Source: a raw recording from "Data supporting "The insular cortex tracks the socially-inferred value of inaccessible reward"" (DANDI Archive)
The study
The authors image the anterior insular cortex of male mice trained that a cue predicts a milkshake reward. On separate days the reward is out of reach while three, one or no other mice can get it. They ask how the insula represents a reward only others can reach, and whether exclusion changes responses to pain.

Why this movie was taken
It is one of many recordings, not chosen for its content and possibly uneventful. It shows part of the touch and pain test after a session in which three other mice could get the reward. The awake wild-type C57BL/6J male (Cage20-M2, intermediate rank) was imaged by one-photon miniscope through a GRIN lens. GCaMP7f brightens when neurons are active. Left: fluorescence. Right: dF/F against each pixel's 25th percentile in this clip, -4.4% (black) to +48.4% (white). The 59.7 s clip starts 5.3 min into a 24 min recording; 200 frames, each averaging 3 raw frames, about 0.3 s apart. A 2.0 g von Frey filament was applied at about 14.9 s and 54.0 s (times may be approximate). Scale not recorded. The stored movie was motion-corrected, 8-bit and apparently spatially filtered: dF/F is only relative, and dark halos may be artefacts. No bleaching correction was added.

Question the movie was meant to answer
Does activity in the imaged field change around the filament touches, and if so, where, when and for how long, compared with the rest of the clip?

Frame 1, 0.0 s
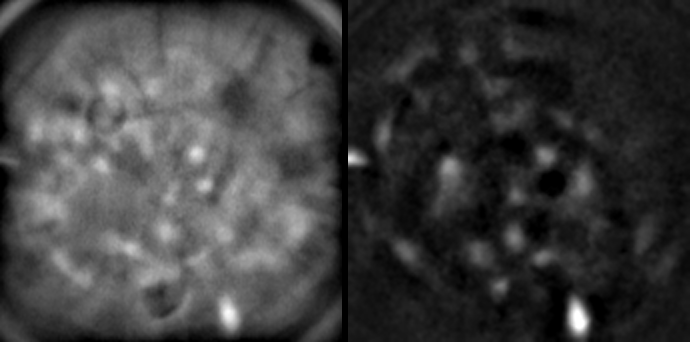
The anterior insular cortex combines signals from the body, including taste, touch and pain, with motivational context, through excitatory neurons kept in check by local inhibitory cells. Here GCaMP7f reports calcium entering neurons as they fire. A burst raises the signal quickly and it fades over roughly a second or more, so brightness reflects recent spiking rather than single spikes. The GRIN lens collects both in-focus cell bodies and a haze from out-of-focus cells and neuropil, crossed by dark, branching lines that are probably blood vessels absorbing light.

The experiment will press a 2.0 g filament on the mouse, which should recruit mechanosensory and perhaps nociceptive pathways that reach the insula through thalamus and other cortex. The first touch is about 15 s away, so this is ongoing activity in an awake animal.

That activity is sparse and uneven. One neuron near the lens margin is strongly active, and a group of more central cells is modestly above baseline, while most tissue sits near it. One central cell, bright in fluorescence, falls below its own 25th percentile, so it is probably quieter now than for most of the clip, although a filtering halo could deepen the dip. The bright spot at the opposite lens edge may be a cell or residual motion.

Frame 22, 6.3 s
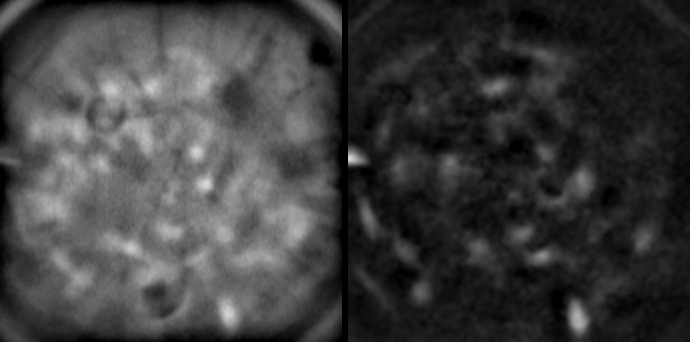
The network keeps reshuffling which neurons fire before any touch, so the insula's baseline is itself dynamic. A peripheral neuron that was silent at the start switches on between about 1 and 2 s, peaks near 3 s and is still fading at 6.3 s. This quick rise and slower fall fits a burst followed by GCaMP7f decay, probably with some continued firing. An elongated neuron closer to the centre doubles its signal between about 2 and 3.3 s, then loses roughly two-thirds of that gain by 6.3 s, another burst that was not sustained.

Meanwhile, the strongly active margin neuron and several central cells dim over seconds. Their firing may be tapering off, although the peripheral neuron's own burst is also slow to clear, so a gradual fade alone does not prove continued firing. Since other cells rise, bleaching alone cannot explain it. The quiet central cell climbs back toward its baseline from about 4 s and brightens in raw fluorescence, supporting a real change in its activity, although its uneven filling could include a small tissue shift.

Without a delivered touch, these changes probably reflect internal state, movement or ongoing cortical input; any touch response must stand out from them.

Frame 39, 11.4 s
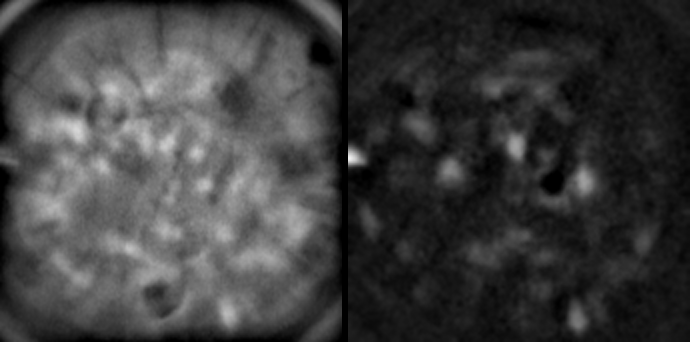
Activity passes to a different set of neurons, still about 3.5 s before the listed touch. The sharpest event is a central neuron that was at baseline at 10.2 s and is bright by 11.4 s in both fluorescence and dF/F, as expected for calcium entering during a fresh burst. A neuron toward the upper lens margin begins to rise with it, more weakly, from about 10.5 s. Two other cells follow slower courses: one to the central neuron's side strengthens by about 8 s and stays bright, probably through repeated firing, while a more peripheral one switches on by 8.1 s and then slowly declines.

Meanwhile the margin neuron and several cells on its side of the field keep fading. The quiet central cell's recovery did not last: it sinks again, most deeply from 10.5 s, as the elongated neuron beside it brightens. Its raw fluorescence dims too, so it probably fires less, though a halo from that neighbour could exaggerate the drop. Local inhibition is possible but untested here. Isolated bursts like these can therefore arise without a recorded touch.

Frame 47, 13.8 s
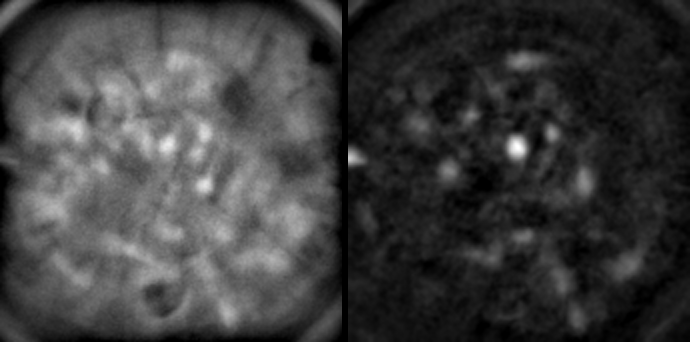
The insula is recruiting a wave of neurons one to two seconds before the listed touch. The central neuron that switched on at 11.4 s keeps brightening to 13.8 s; GCaMP7f would be fading after a single burst, so the cell is probably still firing. A smaller neuron nearby emerges from about 12 s and keeps climbing, while a peripheral one on the same side strengthens from about 11.4 to 13.2 s. An elongated structure just inside the lower margin lights up between 12.6 and 13.2 s in raw fluorescence too, and a cell by the opposite lens edge brightens weakly with it. The neuron at the lower margin itself goes on fading, so activity is again being redistributed rather than rising everywhere.

The quiet central cell climbs from deeply below baseline at 12.6 s to above it by 13.8 s, and brightens in raw fluorescence. Its elongated neighbour dims only slightly, so a halo from that cell is unlikely to explain the dip; resumed firing fits better, though a small tissue shift could contribute.

Because touch times are approximate, an early response or the experimenter's approach cannot be excluded, but the central neuron's rise began well beforehand.

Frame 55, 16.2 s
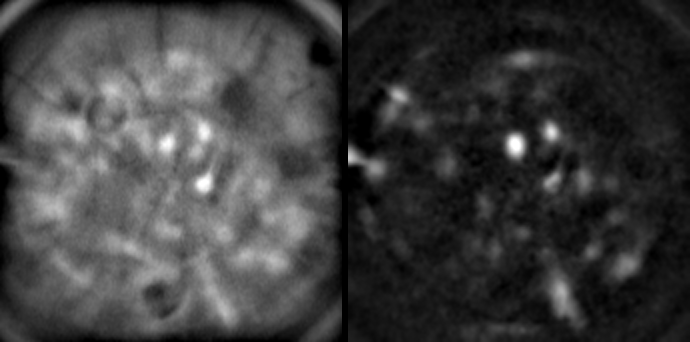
The insula's wave of recruitment carries on through the listed 14.9 s touch, with no step up in the number of cells joining and no field-wide surge. The elongated structure near the lower margin, already active for about two seconds, holds level until 14.7 s and then doubles by 16.2 s. An upper peripheral neuron also climbs throughout, having started by 13.8 s. The cells that rise only after 14.9 s are better candidates: a small body beside that upper neuron and one further in from the lower margin both start at about 15.3 s, and a cell by the lens edge, which had flickered weakly at 13.2 s, brightens strongly from 15.6 to 16.2 s. All of them brighten in raw fluorescence too. The central neuron stays bright and its small neighbour strengthens, extending earlier trends, while several moderately active cells fade.

The quiet central cell continues the climb it began about 13 s, appearing as a crescent beside a dark band by 16.2 s. The tissue shifts slightly at 15.0 to 15.3 s, far less than a cell's width, which may sharpen that crescent and contribute to the first small jumps. It cannot explain rises that continue for another second, so these cells are probably firing, whether from touch, movement or the ongoing wave.

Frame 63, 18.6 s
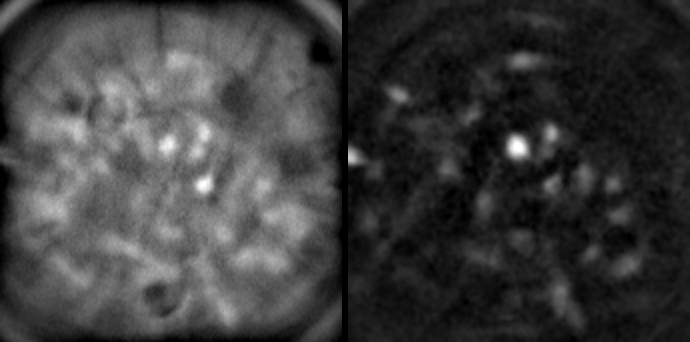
The insula's candidate touch responses are ending, while activity that began before the touch continues. The cell by the lens edge fades mostly between 16.5 and 17.1 s, and the elongated structure near the lower margin declines more slowly to 18.6 s, dimming in raw fluorescence too. Each had its main rise within about a second of the listed touch, so brief firing followed by GCaMP7f decay fits, but both had already begun to brighten before the touch. The upper peripheral neuron also dims by 17.1 s, then levels off. The cell further in from the lower margin rises on to about 17.4 s before fading. The central neuron stays bright throughout, so it is probably still firing, whether or not touch contributed.

Its small neighbour weakens as an adjoining body emerges by 17.4 s, and a peripheral cell on that side strengthens by 18.3 s, so recruitment remains local.

At 17.1 to 17.4 s, thin paired light and dark edges follow vessels and the ring, indicating another brief tissue shift. The candidate cells stay dim after it settles, so this shift alone cannot explain their fading, but one touch cannot separate a sensory response from movement or spontaneous activity.

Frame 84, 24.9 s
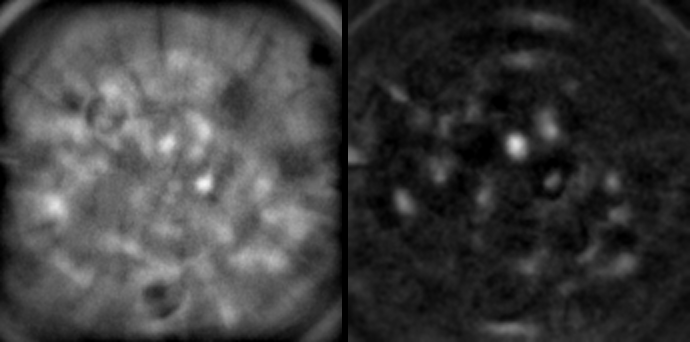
The insula keeps passing activity between individual cells 4 to 10 s after the touch, too late for a simple touch-locked response. A neuron below the long-active central cell, weakly active earlier, rises steeply after 19.8 s, peaks near 21.6 s and has lost more than half of its signal by 24.9 s, as expected for a burst followed by GCaMP7f decay. As it declines, a peripheral neuron on that side emerges at 21.6 s, is bright in raw fluorescence too by 22.8 s, then dims slightly. This sequence does not show that one drives the other.

The central neuron holds its level until 22.8 s and then weakens, so its probable sustained firing, begun before the touch, may finally be tapering. The elongated structure near the lower margin fades away over the same seconds, completing its decline.

At 24.9 s the ring sharpens and bands appear at the lens margins, suggesting another shift in tissue or focus. This could deepen the final dimming, but the central neuron was already weaker at 24.0 s.

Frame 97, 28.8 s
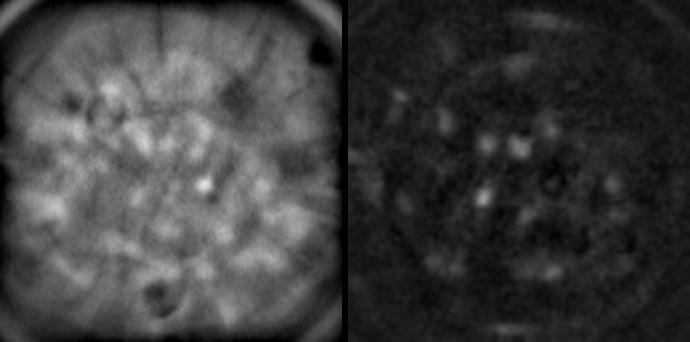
The central neuron's long active bout, begun before the touch, is winding down as its neighbours switch on. Its dF/F roughly halves from 24.9 to 28.8 s, and it dims in raw fluorescence too. The fade outlasts the tissue shift noted at 24.9 s, which supports a real decline. Single bursts elsewhere in this field have taken about 2 to 5 s to lose half their signal, so this pace fits either tapering firing or calcium clearing after firing stopped. The peripheral neuron that peaked near 22.8 s also fades gradually.

Beside the central neuron, a cell appears between 27.0 and 27.6 s and stays active. Below, a faint elongated signal becomes a compact, brighter body by 27.0 s and is strongest at 28.8 s. It sits where the neuron burst near 21.6 s, so this is probably the same cell firing again. The overlap does not show that one cell drives another.

These onsets come about 12 to 14 s after the touch, so they are probably ongoing activity. The ring looks less complete at 28.8 s, so signals new in that frame, including one near it, could reflect another shift.

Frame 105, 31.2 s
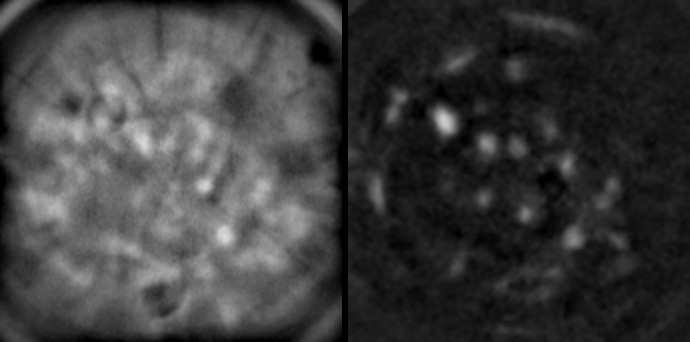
The insula moves through another wave of local recruitment, 14 to 16 s after the touch and well before the next, so this is probably ongoing activity. About a dozen sites are rising at once near 29 s, as many as around the listed touch. A neuron on the upper periphery climbs steeply from 28.8 to 30.0 s and has faded only slightly by 31.2 s, suggesting a strong burst. Two small bodies further out rise with it but fade sooner, perhaps sharing input.

A lower peripheral body brightens from 29.1 s, peaks near 30.0 s and has lost more than half its rise by 31.2 s. A thin line toward the cell that peaked at 28.8 s comes and goes with it while that cell fades. The line is therefore probably the lower neuron's process, filling with calcium during its burst, rather than a sign that the two cells communicate.

On the opposite side, a compact neuron emerges after 30.3 s and brightens in raw fluorescence too. The quiet central cell dips again while a small signal beside it climbs from 30.3 s, in raw fluorescence as well. Their opposite courses suggest that this is a separate cell, although strengthening arcs at the lens margins leave a slight focus shift possible.

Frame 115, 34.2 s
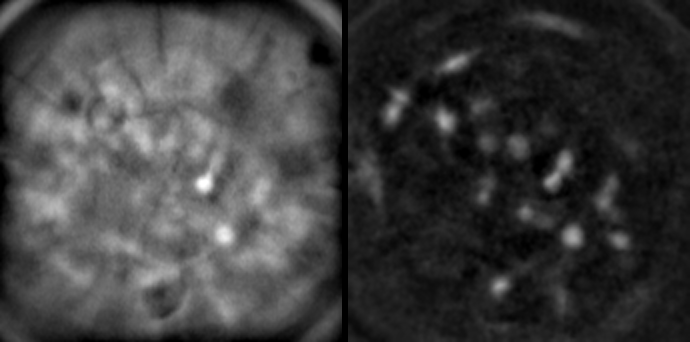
The quiet central cell swings from below baseline to one of the brighter signals in its part of the field, about 18 s after the touch and 20 s before the next. It is deepest near 32.4 s, crosses baseline by about 33 s and keeps rising to 34.2 s, with a bright raw-fluorescence body. The small signal that lit beside it from 30.3 s brightens again and now joins it as a stalk. It had been active while the body was at its lowest, so it is probably a second cell lying against the body's process rather than only a dendrite. The elongated neuron on the body's other side is a different cell and is fading.

The structure near the lower margin that was active around the touch brightens again from about 32 s, peaks near 33 s and then fades, with no touch listed. Its activity is therefore not specific to touch.

The upper peripheral neuron peaks near 31.8 s and then fades over seconds, as after a burst. Meanwhile, a lower peripheral body strengthens from 32.1 s, a compact neuron below the quiet cell steps up by 33.3 s, and a cell beside that one emerges. These separate time courses fit ongoing local activity, although the broadening lens-edge band leaves a small focus shift possible.

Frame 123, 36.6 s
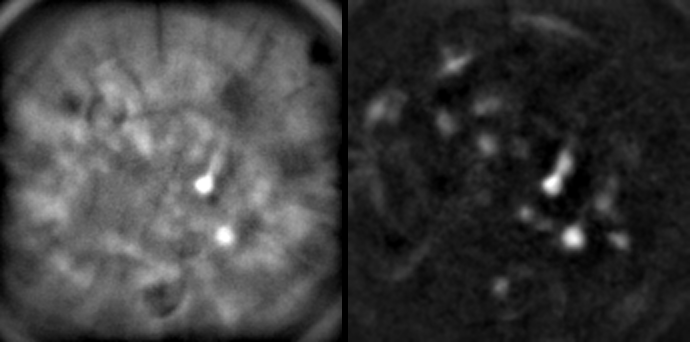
The insula's activity is concentrating in two cells about 20 to 22 s after the touch and well before the next, so this is probably ongoing activity. The quiet central cell keeps climbing, with its body overtaking the stalk by about 35.4 s and becoming one of the two brightest signals in the field. A rise lasting more than three seconds suggests sustained firing rather than one burst. The stalk levels off from about 34.8 s and then declines while the body still rises, so the two are probably separate cells, although the body may also have a thin process there.

The compact neuron below weakens slightly around 35.1 s, then strengthens by 36.3 s to rival the quiet cell, probably from renewed firing. Vessel and lens-edge outlines show a slight tissue or focus shift at 35.1 to 35.4 s, so the dip is uncertain. Both cells stay bright after it eases.

Elsewhere, a small cell strengthens by 36.3 s as its neighbour fades, while the lower peripheral body and several upper peripheral cells decline over seconds. This does not look like field-wide recruitment, and the two cells' overlapping rises do not establish a connection.

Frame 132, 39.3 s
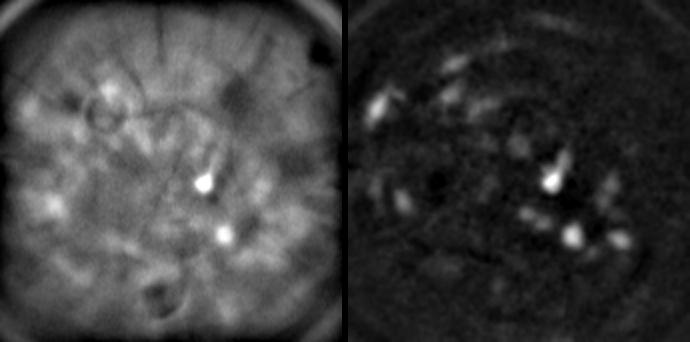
The insula hands activity on to other cells 22 to 24 s after the touch and about 15 s before the next, so this is probably ongoing activity. The quiet central cell's body stays very bright while its stalk dims in both dF/F and raw fluorescence, and a small lobe on its other flank lights up by 37.5 s. The body is therefore probably still firing, and the three diverging signals favour neighbouring cells over one soma and dendrite. The compact neuron below weakens by about a fifth after 37.2 s.

On the far side of the field, a lower peripheral cell emerges around 38.4 s and brightens in raw fluorescence too, a second burst from the site that peaked near 23 s. A cell at the lens periphery above it, rising since about 35 s, strengthens further over the same second. Beside the ring, one cell fades by about 37.8 s before its neighbour appears at 38.4 s. The ring changes little in contrast and faint arcs strengthen by 39.0 s, so a small focus shift may contribute to these changes.

Nearer the centre, one cell fades gradually while its neighbour stays modestly active. On the opposite side, a small cell strengthens by 39.0 s, so recruitment remains scattered.

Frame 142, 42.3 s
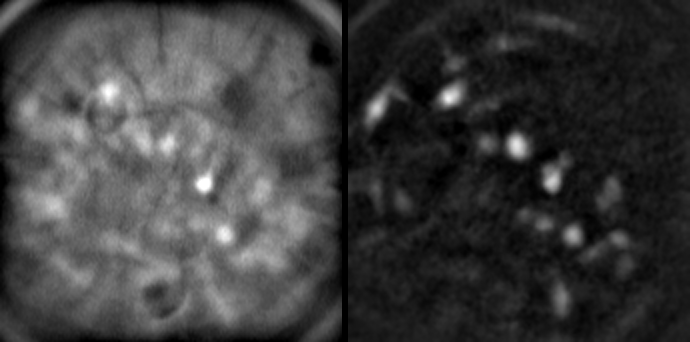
The insula shifts activity to a new combination of neurons 24 to 27 s after the touch and about 12 s before the next, so this is probably ongoing activity. The central neuron that fired through the first touch, only modestly active since, climbs again from 40.2 s, is bright by 41.4 s and peaks by 42.3 s, in raw fluorescence too; this fits repeated firing over one to two seconds. Its return shows that its strong activity does not require a touch. A cell just above the ring builds more gradually. The structure near the lower margin brightens from about 40.8 s and peaks near 42 s, again in raw fluorescence and at the place where it rose around the touch and near 33 s, so its activity is not specific to touch.

The quiet central cell's body now dims along with its stalk, and the compact neuron below fades over seconds, so their long bouts are probably tapering. A streak reaching toward a neighbouring cell appears by 40.8 s and weakens by 42.3 s while that cell only slowly declines; it could be a process or a separate neuron.

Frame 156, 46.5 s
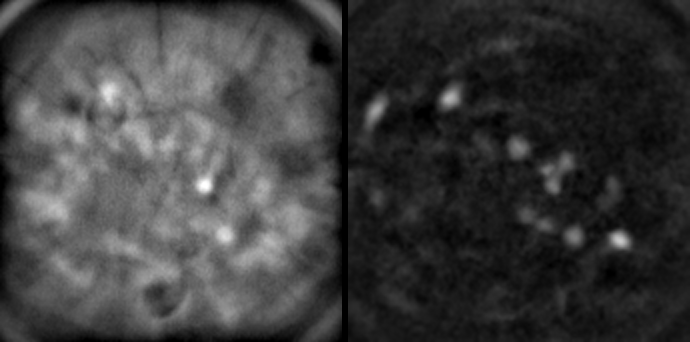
The insula's last round of recruitment is subsiding, 27 to 32 s after the first touch and at least 7 s before the next. The central neuron, past its second bout, fades steadily over the four seconds in both dF/F and raw fluorescence. It loses about half its signal, a pace like that of other bursts in this field, so calcium clearance could explain it without continued firing. The cell above the ring declines only modestly, while the elongated body near the lower margin has lost about two-thirds of its rise by 46.5 s.

One peripheral neuron opposes the trend: it steps up by 43.8 s, roughly holds, then strengthens again at 46.5 s, probably from renewed firing.

The quiet central cell's body keeps dimming as the lobe beside it separates from about 42.9 s, and at 46.5 s the stalk brightens. These opposite changes weaken the soma-and-dendrite reading and favour closely packed cells. However, the ring and vessels change appearance at 46.5 s, so a tissue or focus shift could produce part of that final rise.

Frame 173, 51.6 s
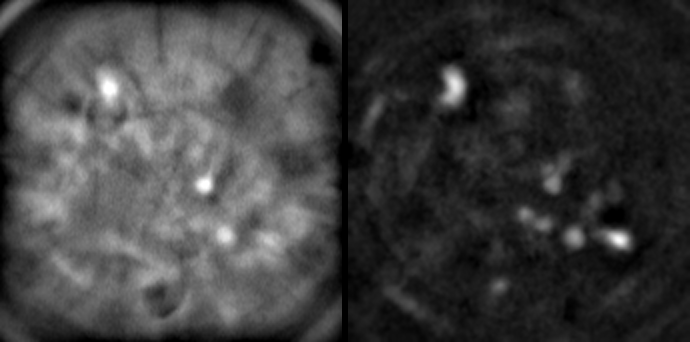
The insula recruits another scattered set of cells 2 to 7 s before the second listed touch, so this is probably ongoing activity, although touch times are approximate and the latest changes could include the experimenter's approach. The strongest change is above the ring: from about 48.6 s the signal there extends into a crescent and keeps brightening to 51.6 s, in raw fluorescence too. The cell active there since about 38 s holds steady at one end while the other end grows severalfold, so a second neuron has probably joined it with sustained firing.

A lower body, the one that was active near 35 s, reappears by 47.4 s, peaks near 48.6 s and fades slowly, as after a short burst, while the lens-edge cell and one central cell decline over seconds.

In the quiet central cell's cluster, the second lobe peaks around 47.7 to 48.3 s while the body dims; by 51.6 s the body is brighter again and the lobe weaker. This further favours separate, tightly packed cells. However, the compact neuron below also dims and recovers, and vessel-like edges and lens arcs strengthen from 49.8 s, so a focus shift may contribute to both recoveries.

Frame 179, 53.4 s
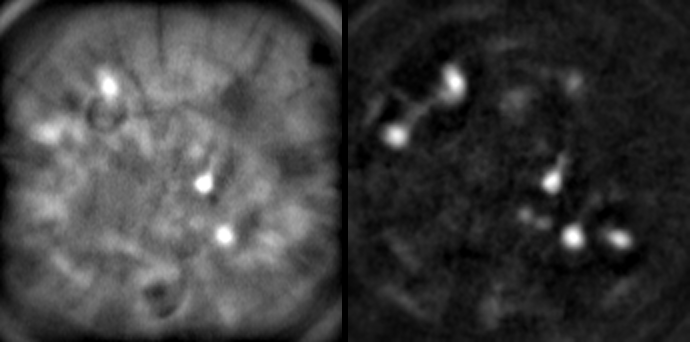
The insula recruits several separated cells in the two seconds before the listed 54.0 s touch, so their rises began too early for a simple touch response unless that time is late; the experimenter's approach is another possibility. The clearest onset is a peripheral neuron near the ring, starting at about 51.9 s and climbing steadily to 53.4 s in raw fluorescence too, which fits repeated firing. A thin line between it and the crescent cell appears by 52.8 s and strengthens with it, so it may be the newly active neuron's process filling with calcium. It runs beside the ring, so focus could contribute, and it is not evidence of a connection.

The quiet central cell's body and the compact neuron below also brighten progressively, probably from renewed firing. As the lobe fades, the stalk narrows to a thin line from the body. That line may be the body's own dendrite, but the stalk's overall signal stays level while the body's rises by more than half, so the rounder stalk signal seen earlier probably belonged to another cell. The nearby neuron toward the lens margin dims, so recruitment remains selective.

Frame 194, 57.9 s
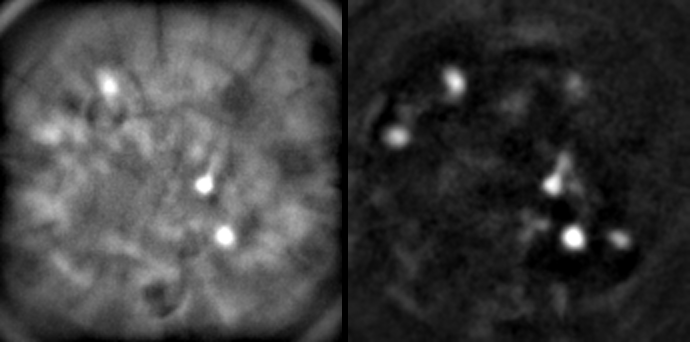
The insula again shows no field-wide surge around the listed 54.0 s touch. The best candidate response is the elongated structure near the lower margin, which starts to rise at 54.3 s, is strongest around 55.5 to 56.1 s and has lost about half its signal by 57.9 s, a course that fits brief firing and GCaMP7f decay. It lies where a structure was active around the first touch, but that rise began about two seconds before the touch, and the same place also brightened near 33 and 42 s with no touch listed. Its good timing here could therefore be chance. Faint outlines near it at 54.0 s suggest a tissue shift, so movement could also contribute.

The neuron near the ring peaks around 54.0 s and then declines, and its link to the crescent cell fades with it, supporting a process emptying of calcium. The quiet central cell's body and the compact neuron both weaken slightly after the touch. The body recovers with its stalk by about 56.4 s and the compact neuron by 57.3 s, probably from renewed firing. Both were active beforehand and recover two to three seconds after the touch, so touch need not have driven them.

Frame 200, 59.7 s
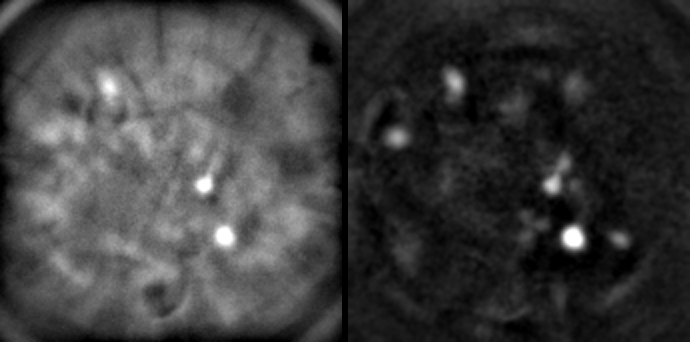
The insula's active cells are mostly winding down 4 to 6 s after the listed second touch, while the compact neuron below the quiet central cell stays strongly active. Its dF/F holds at or near the top of the display range, so continued firing is likely, but any further rise could be hidden. The quiet central cell's body and stalk fade together, as do the crescent cell and the neuron near the ring. These gradual declines fit tapering firing and calcium clearance. The shared fade of body and stalk is compatible with one cell and its dendrite, but their separate rises earlier favour two cells.

A diffuse patch on the lower periphery rises modestly around 58.5 to 59.1 s, then weakens; it could be out-of-focus cells or neuropil. Lens-edge arcs strengthen from 59.1 s, so a focus shift may contribute to the late dimming.

Across the clip, the imaged activity is sparse and shifting throughout. The lower-margin structure was rising around both touches, but it began before the first and rose at least twice more without one, so it does not establish a touch response.

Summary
The anterior insula combines bodily signals with motivational context. Here GCaMP7f reports recent firing: calcium rises quickly, and single bursts in this field take about 2 to 5 s to lose half their signal. Throughout this minute, activity was sparse and passed between small sets of cells, in waves. At 0.0 s, a lower-margin neuron and several central cells were active, then faded. A central neuron switched on after 10.2 s, before the first listed touch (14.9 s), stayed bright until about 23 s, and fired again near 42 s. An elongated lower-margin structure lit from 12.9 s and brightened further to 16.2 s, as a lens-edge cell and two others rose. Further waves followed near 29 and 38 s without a listed touch. The quiet central cell, active at 13 to 31 s, rose again from about 33 s and was among the brightest by 36.6 s. A second cell joined the one above the ring from about 48.6 s. After the second touch (54.0 s), the lower-margin structure rose again, peaking near 56 s, while the compact neuron below the quiet cell strengthened from 56.4 s and was still bright at 59.7 s.

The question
Activity changes around both touches, but no more than between them, so this clip shows no clear touch response. Of 55 tracked sites, up to 12 were rising at once around the first touch, but that wave had started by about 12.3 s; 12 were rising near 29 s and 10 near 38 s with no touch, and only 2 or 3 around 54.0 s. Another mouse's recording with the same filament showed no extra recruitment at its touch either. The best single candidate, the lower-margin structure, rises right after the second touch (54.3 s, half gone by 57.9 s). However, it began about 2 s before the first and rose again near 33 and 42 s. A few cells start at 15.3 to 15.6 s, including the lens-edge cell, and did not clearly repeat at 54.0 s. Small tissue shifts, approximate timing and only two touches mean that a weak response in a few cells cannot be excluded.

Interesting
1. Some neurons stay active far longer than single bursts here: the central neuron is bright from 11.4 to about 23 s and returns at 42 s, and the compact neuron is active, with fluctuations, from about 30 s to the end. This could be persistent firing tied to internal state. I am fairly confident in the long activity, not its cause, because clearance is slow. Spike inference with simultaneous face, body and breathing recordings could test it.

2. The quiet central cell's body, stalk and lobe follow different courses: the stalk rises at 30.3 s while the body sinks, and stays level at 52 s while the body climbs. They are probably packed cells, with a thin process of the body overlapping the stalk. Confidence is moderate. Two-photon imaging with sparse labelling would separate these.

3. Recruitment comes in waves (about 12 to 16, 28 to 31 and 37 to 39 s) unrelated to the listed touches. They may follow movement or arousal, or anticipation of the experimenter in the first case. Confidence is low. Many randomised touches, sham approaches and video could test this, comparing responses with shuffled event times.

